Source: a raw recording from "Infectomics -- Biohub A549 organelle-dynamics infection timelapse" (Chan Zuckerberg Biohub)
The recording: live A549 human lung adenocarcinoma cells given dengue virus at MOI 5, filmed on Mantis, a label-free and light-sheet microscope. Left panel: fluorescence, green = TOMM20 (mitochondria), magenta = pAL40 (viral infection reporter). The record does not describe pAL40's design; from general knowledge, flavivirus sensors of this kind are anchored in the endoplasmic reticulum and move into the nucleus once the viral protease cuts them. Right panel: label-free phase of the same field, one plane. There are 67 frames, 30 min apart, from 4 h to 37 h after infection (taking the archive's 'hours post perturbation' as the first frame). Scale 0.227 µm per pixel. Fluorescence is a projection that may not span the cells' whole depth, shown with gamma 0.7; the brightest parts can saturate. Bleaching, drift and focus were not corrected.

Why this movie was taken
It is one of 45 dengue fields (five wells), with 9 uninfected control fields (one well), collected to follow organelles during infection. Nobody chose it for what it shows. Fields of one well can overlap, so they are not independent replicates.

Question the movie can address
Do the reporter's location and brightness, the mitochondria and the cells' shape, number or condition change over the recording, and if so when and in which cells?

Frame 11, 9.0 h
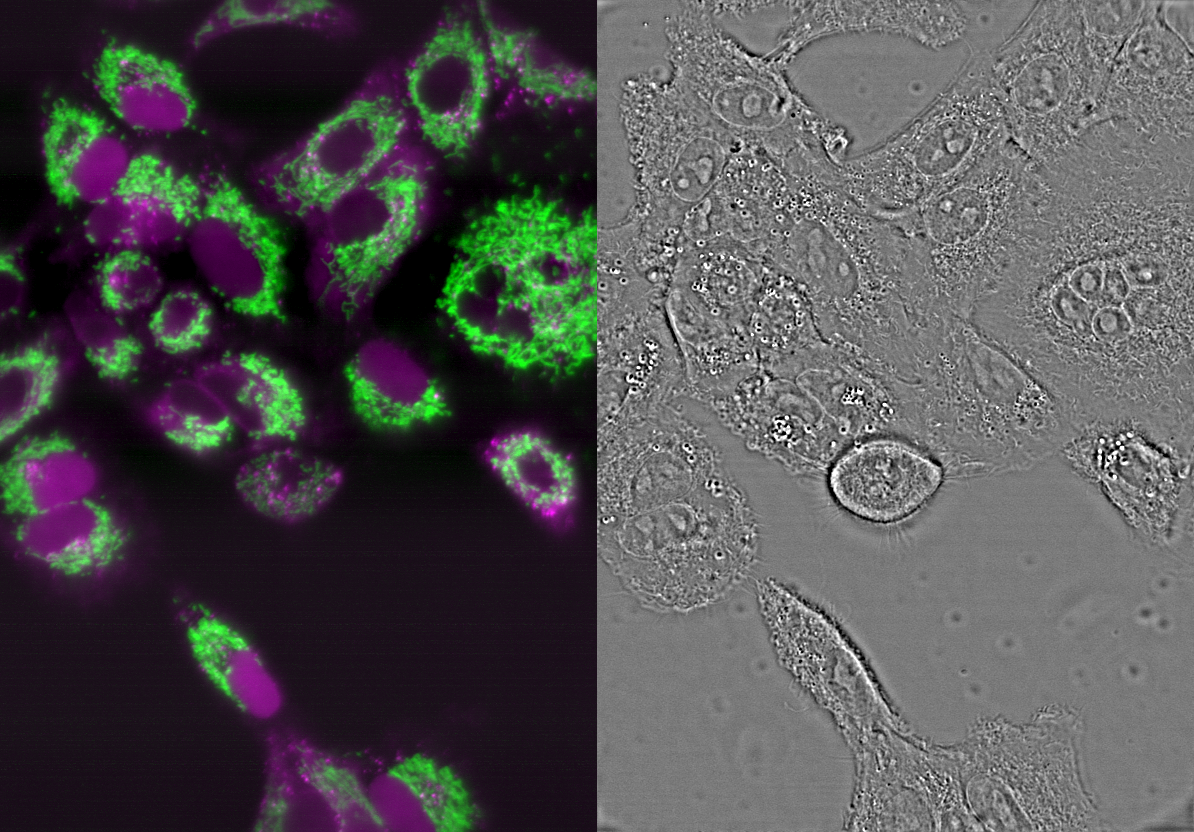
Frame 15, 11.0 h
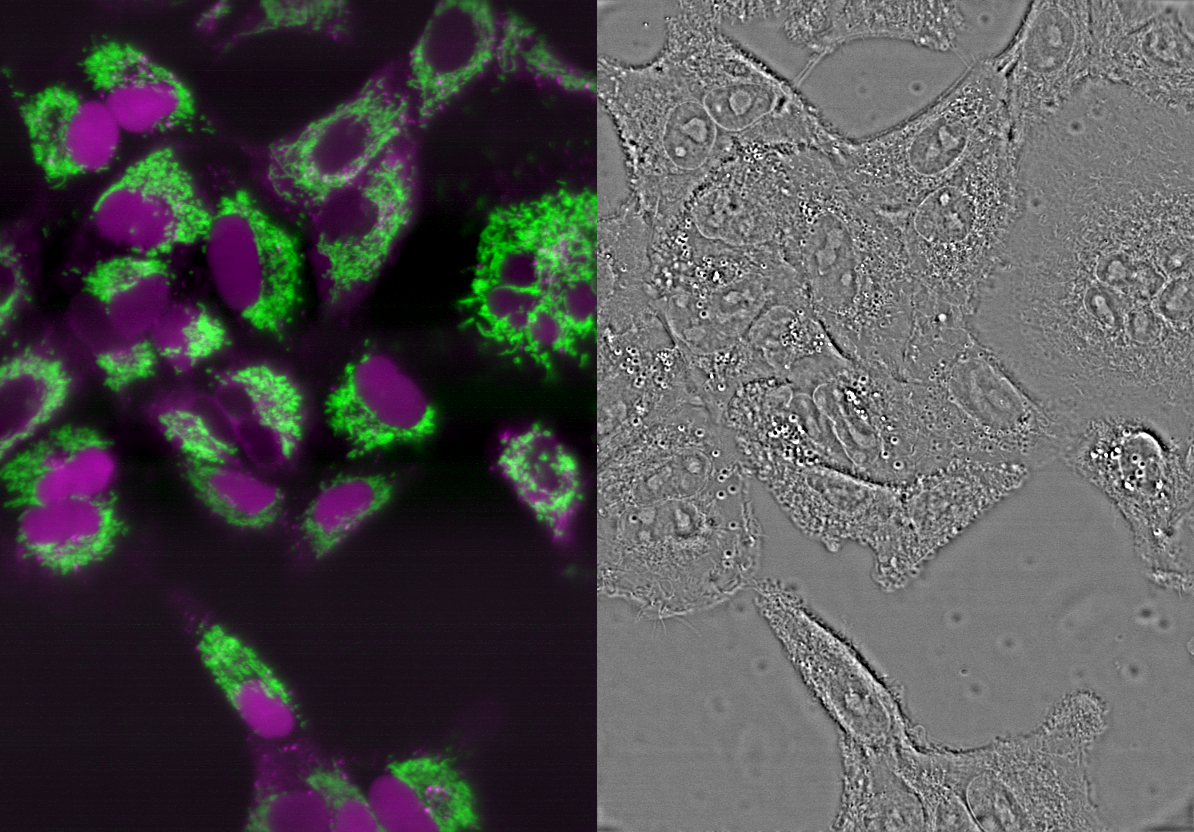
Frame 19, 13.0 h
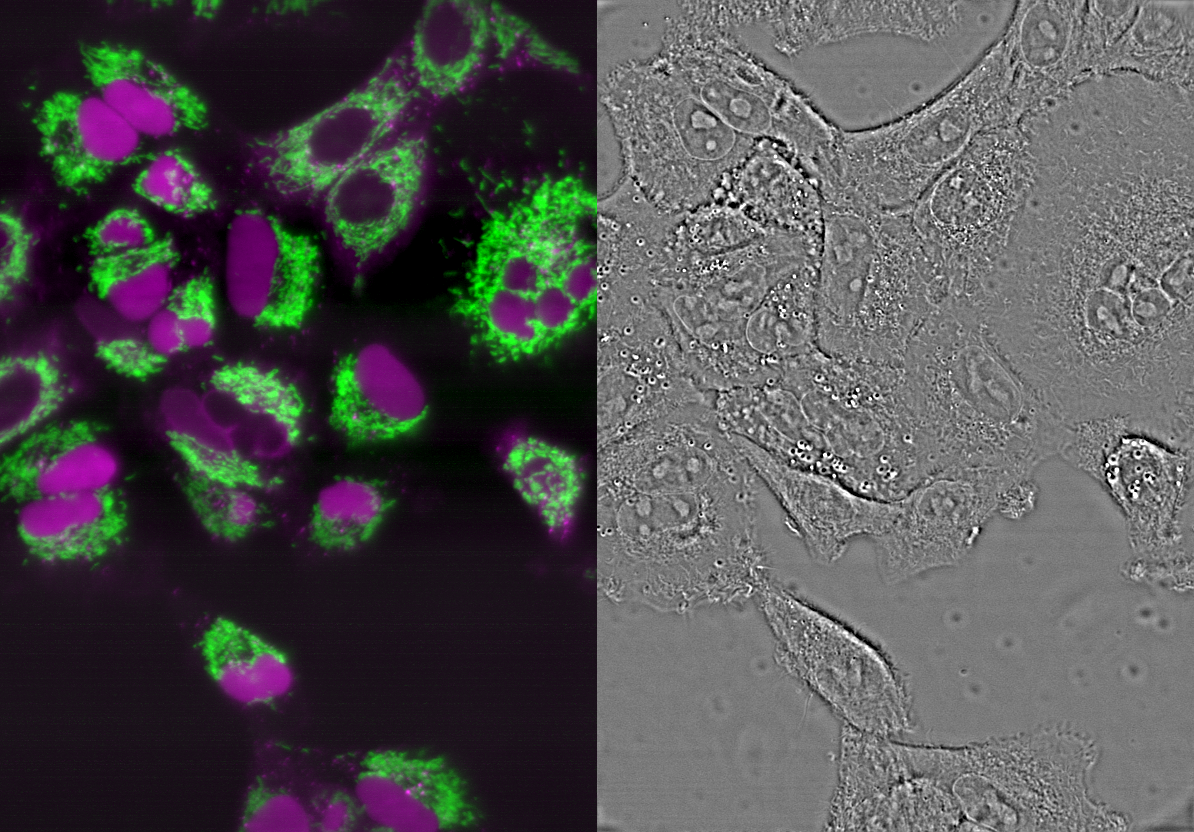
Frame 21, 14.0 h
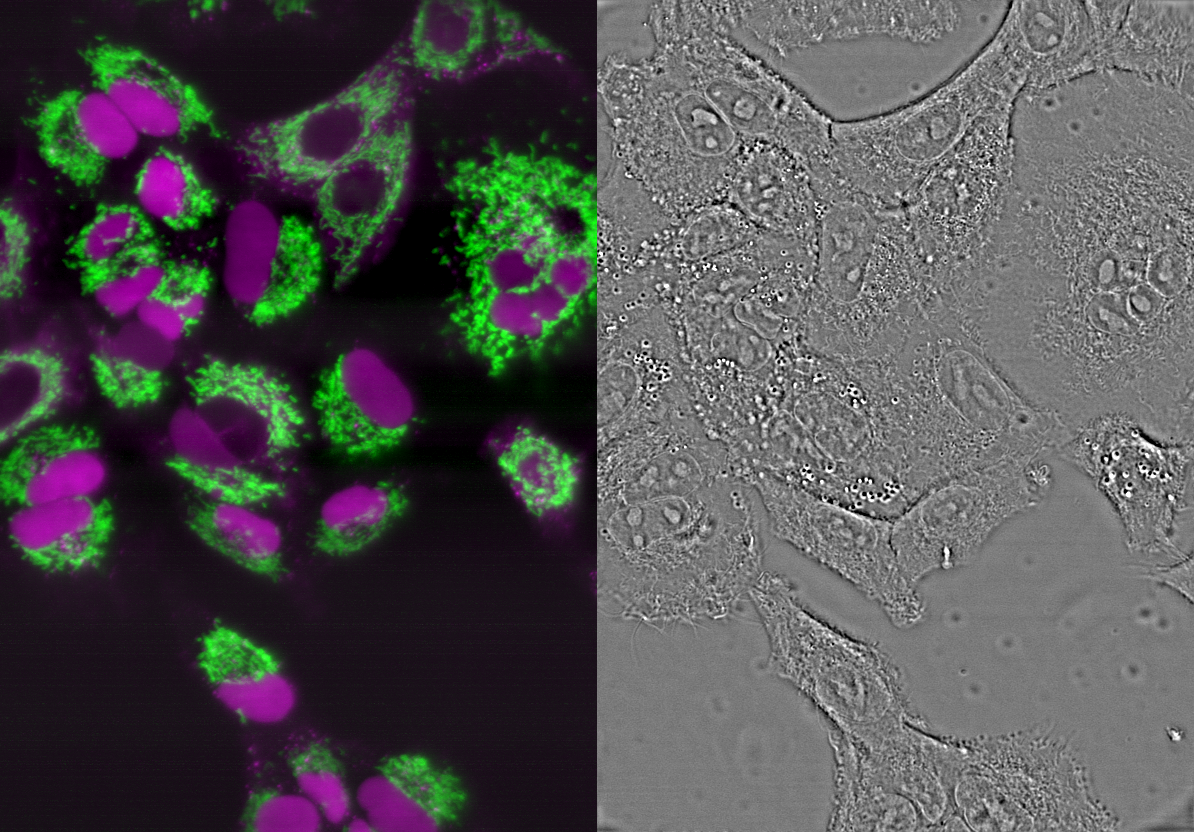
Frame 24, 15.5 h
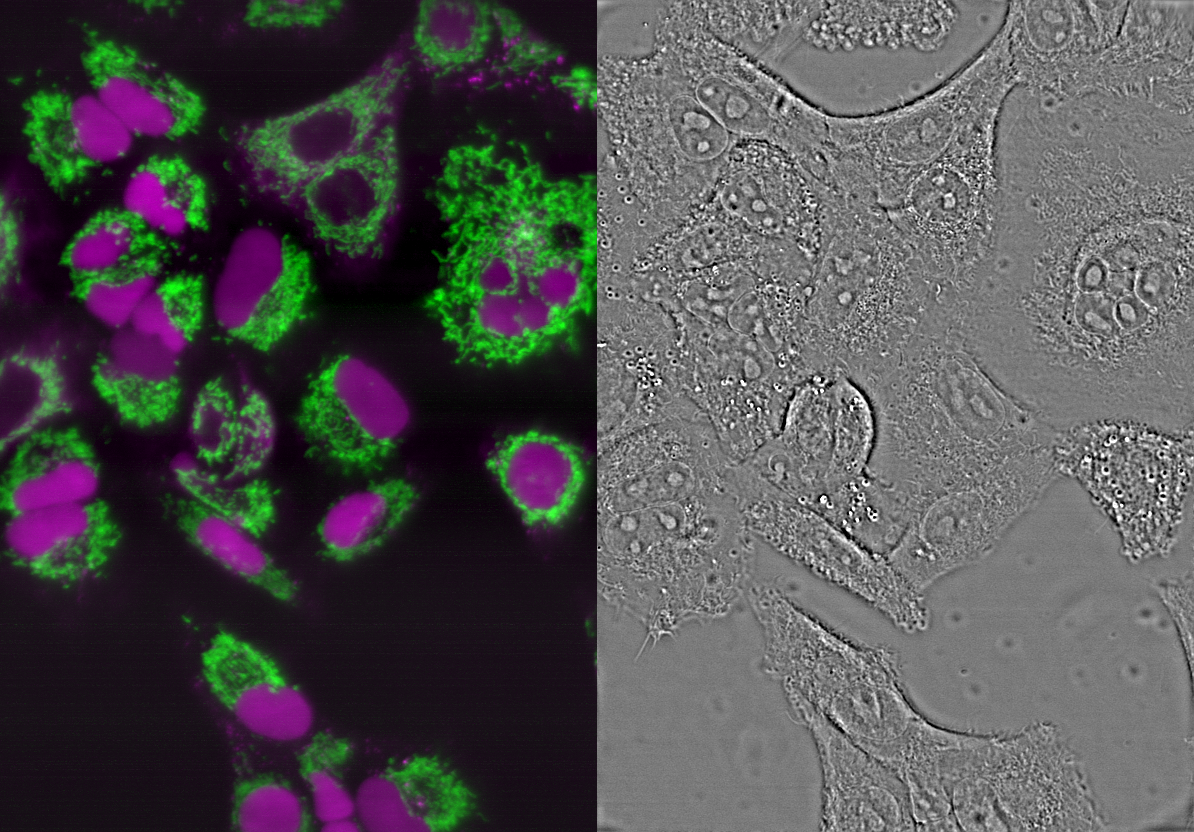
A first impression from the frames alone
Daughters seem to inherit their mother's cut-sensor pool, so nuclear pAL40 records family history as well as current protease activity. Frames: in positive mothers nuclear pAL40 disperses at rounding and small daughter nuclei hold it again within about 0.5-1 h. In the 29.5-31 h division the reporter passes from nucleus plus cytoplasm to nucleus only. Daughters of two dim mothers stay largely unfilled, and those of the 8.5 h divider need hours to fill. Knowledge: a soluble protein with a nuclear import signal disperses when the envelope opens and is re-imported afterwards. Inference: a daughter can score as infected without any new cleavage, which would bias automated infection timing. The contrast within one field makes this more than ordinary mitosis.

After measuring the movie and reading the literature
Daughter cells inherit the mother's infection-sensor signal
In all nine hand-picked divisions of cells whose nuclei already glowed with the infection sensor, the glow spread through the rounded cell and was back in both daughters' nuclei about half an hour to an hour after it was last seen dispersed, so a daughter's glow probably reports in part what happened in her mother; the cause was not tested directly.

The cause is untested: the dataset has no protease inhibitor and no uncleavable sensor, and the record does not describe pAL40. What follows separates what was seen from what is inferred.

Cells carrying the dengue sensor fill their nuclei with it during infection. In 9 of 9 hand-picked mitoses of clearly positive mothers, five in well B3 and four in A4, the nuclear signal spread through the rounded cell and then returned to both daughter nuclei. The 29.5 h division shows the step between: at 30.5 h reporter lies in cytoplasm and nascent nuclei, and at 31 h almost only in the nuclei.

The amounts fit inheritance approximately. Half an hour after two nuclei appeared, daughters together held 0.85-1.39 times the mother's nuclear signal in the six events still measurable, with nuclear means of 0.28-0.72; 99% of interphase-like steps gained less than 0.06. Conservation is not strict: whole-cell signal during mitosis was only about 0.65 of the mother's in the two usable masks, and two events later reached 1.5-1.9, one probably inflated by a split mask.

Division alone did not fill nuclei. Four of four daughters of two dark mothers in the same field stayed dark, as did four of four measured daughters in three uninfected mitoses. But the contrast is not all-or-none: in the other two of four dark dengue mothers examined (8.5 h in B3, 9 h in B2), daughters filled within about 1-4 h, gradually, while infection was spreading through neighbours.

The best explanation is ordinary open mitosis: a soluble, import-competent fragment spreads when the envelope opens, is partitioned, and is re-imported. I put this at about 88% as the main source of the first refill. New cleavage by inherited protease may add to it.

The projection could distort amounts, since its type and depth are not stated and rounding changes thickness; this may account for the mitotic deficit, the later excess and the up to threefold sibling differences. It could not produce return to two separate nuclei matched by division in phase.

For use, nuclear signal in a daughter should not be read as a fresh onset. She probably inherits virus too (inference), so she is not shown to be falsely positive, and no timing analysis was run here.

The nearest opened paper, on the FlavER reporter (PMC9640912), reads rising nuclear signal as infection; keyword reading found nothing on division there or in PMC12336820. The cell biology is textbook, so this is a methodological caution, and its only new part is the demonstration in this system.

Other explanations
1. New cleavage by inherited protease supplies the first refill. Against: speed, and the visible diffuse pool before nuclear filling in the 29.5 h event. For: mitotic totals about 0.65, later sums above 1. No inhibitor test. About 8-10% as the main source; about 50% as a later contributor.
2. Mitosis itself lets uncut reporter into nuclei. Against: 8 of 8 measured daughters in 2 dengue and 3 uninfected mitoses dark. For: small transient rises, and filling after the 8.5 h and B2 9 h divisions. About 2%.
3. Projection or rounding artefact. Cannot explain return to two separate nuclei with phase showing division, seen in two wells; can explain much of the scatter in amounts. About 1-2% for the pattern.
4. Filling in 2 of 4 dark dengue mothers' daughters is coincident infection onset, not triggered by division. Likely, untested.

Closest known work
Nearest opened: PMC9640912 (by keyword), FlavER reporter in DENV-infected U2OS. Same: viral protease frees a reporter-NLS, nuclear signal rises in infected and not in mock cells. Differs: no passage on mitosis or daughters was returned. Left as new: only the explicit demonstration, in 9 mitoses, that the nuclear signal passes to daughters.
PMC12336820 (by keyword): same reporter family, nuclear signal read as cleavage kinetics; nothing relevant on mitosis.
PMC11203561 (by keyword): PLpro-ERNuc; cell division only for plasmid entry.
PMC10220866 (by keyword): EV71 MAVS reporters; no match.
PMC12197577 (by keyword): review of live imaging; no match even for general terms, so a weak negative.
PMC7289584, PMC11123513 (abstracts only, a check, not opened): nuclear envelope breakdown and reassembly. Re-import of NLS-tagged proteins after mitosis is textbook knowledge.

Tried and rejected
Automated mitosis search gave 83 (main) and 126 (A4) mostly false candidates; mitoses were therefore hand-picked and the total is unknown. Crop segmentation merged neighbours, replaced by watershed, which may split bilobed nuclei. Fixed-disc ratios were partly mis-centred, replaced by darkest-spot ratios, which lean low and serve only as a presence test. One B2 round cell was dying, not dividing, and one A4 dividing cell carried no reporter. In the first draft I overstated the size of the contrast and omitted the mitotic whole-cell totals. No calls remain for further measurement.

